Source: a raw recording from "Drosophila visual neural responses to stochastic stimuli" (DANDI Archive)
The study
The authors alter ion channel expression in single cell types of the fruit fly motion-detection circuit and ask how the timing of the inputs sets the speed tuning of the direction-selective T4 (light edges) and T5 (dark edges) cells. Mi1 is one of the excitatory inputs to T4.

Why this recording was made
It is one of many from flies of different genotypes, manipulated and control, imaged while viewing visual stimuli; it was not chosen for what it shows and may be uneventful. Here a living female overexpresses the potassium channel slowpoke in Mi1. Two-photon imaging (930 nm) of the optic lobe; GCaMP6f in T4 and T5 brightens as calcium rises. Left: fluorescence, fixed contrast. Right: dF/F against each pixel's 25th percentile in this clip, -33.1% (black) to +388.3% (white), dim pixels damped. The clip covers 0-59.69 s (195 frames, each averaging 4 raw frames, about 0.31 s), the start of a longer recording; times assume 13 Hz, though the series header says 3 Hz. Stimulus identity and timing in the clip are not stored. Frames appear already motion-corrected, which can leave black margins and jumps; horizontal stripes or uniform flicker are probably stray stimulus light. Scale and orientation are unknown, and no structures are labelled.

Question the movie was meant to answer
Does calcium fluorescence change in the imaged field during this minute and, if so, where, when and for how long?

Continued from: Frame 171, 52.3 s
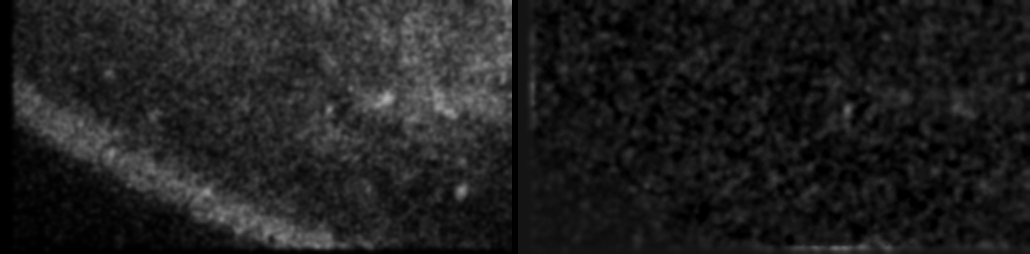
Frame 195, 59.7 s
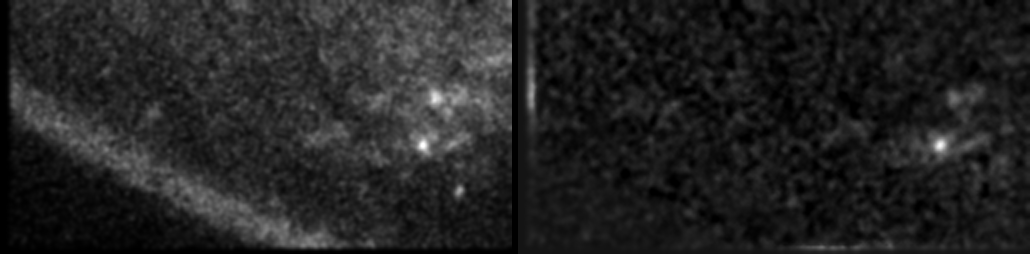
The T4 and T5 arbors stay near baseline calcium for about six seconds, then terminals restart as the clip ends. From 53.5 to 58.5 s no neurite stands out convincingly in dF/F, while the small spot near the field's edge is sharp in most frames, so this looks like real quiet and not lost focus. At 59.4 s swellings near the field's edge, at the place of the arbor that was active from 30 to 36 s, begin to rise, and by 59.7 s they are about one baseline above baseline. In that last frame a second compact swelling, nearer the band, jumps from baseline to a dF/F above 2, with a thin process beside it more weakly raised. Both are probably T4 or T5 terminals with their neurites.

The small spot dimmed at 59.1 s but is sharp again at 59.7 s, so a depth change poorly explains these large, local rises.

The band stays quiet. Stray background light is starting to climb once more, so this may be the first sign of another visual response, but the clip ends before its duration, spread or cause can be judged.

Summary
T4 and T5 compute local motion: T4 cells compare timed ON inputs, including Mi1, while T5 cells serve the OFF pathway. Here extra slowpoke should alter Mi1's voltage timing, but without stimulus records its effect cannot be read. After a weak rise near 1 s the field was quiet until about 10.5 s. From 12.3 to 14.2 s a calcium wave crossed terminals, axons and the dense band together. From about 15 to 23 s activity drifted slowly back along terminals and axons. A fast terminal sequence at 24.3-25.5 s repeated the first direction with little band response. One arbor stayed active from about 30 to 36 s, and at 35.1-36.6 s a second wave crossed band and terminals in reverse. One cluster lingered until about 42.5 s. A brief terminal sequence at 48.3-49.5 s and a new rise at 59.4 s followed. Small tissue shifts accompanied both waves but did not cause them. The band is probably T4 dendrites in medulla layer 10, linked by axons to lobula plate terminals; nothing is labelled, so this is inference.

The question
Largely answered. Calcium fluorescence changes in two kinds of place. The band rises to about two times baseline above baseline in two opposite sweeps, each crossing the imaged stretch in roughly 0.6-0.9 s, and clears over one to several seconds. Terminals across from it respond in the same order, and some last 3-8 s. Durations would stretch roughly fourfold at the header rate. The band signal is good evidence because fluorescence summed across its width is insensitive to sideways shifts and its peak travels steadily; only the thin line on its outer edge is displacement. A visual cause is likely, though not recorded: light in the tissue-free corner rises near 10-14 and 34-37 s and falls near 25 and 47 s, and four other flies' recordings, including genetic controls, show the same light cycle and similarly timed activity.

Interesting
1. The two waves run in opposite directions (12.3-14.2 and 35.1-36.6 s), and the terminal sites they favour overlap only partly. Lobula plate layers tuned to opposite directions could explain this. I am confident of the reversal, less so of the layers. Logged edges in four directions with layer markers would test it.

2. The band responds strongly while background light rises, and weakly or not at all while it falls (about 25 and 48 s), when terminals still respond. That fits T4 dendrites in the band and T5 input to the terminals. Confidence is moderate, from two of each. Separate T4 and T5 labelling with light and dark edges would settle it.

3. Some terminals stay raised for seconds after their neighbours stop (20-24, 37-42.5 s). Sustained visual input, slow clearance or altered Mi1 timing are all possible; the last is a guess. Matched controls with identical logged stimuli would separate them.

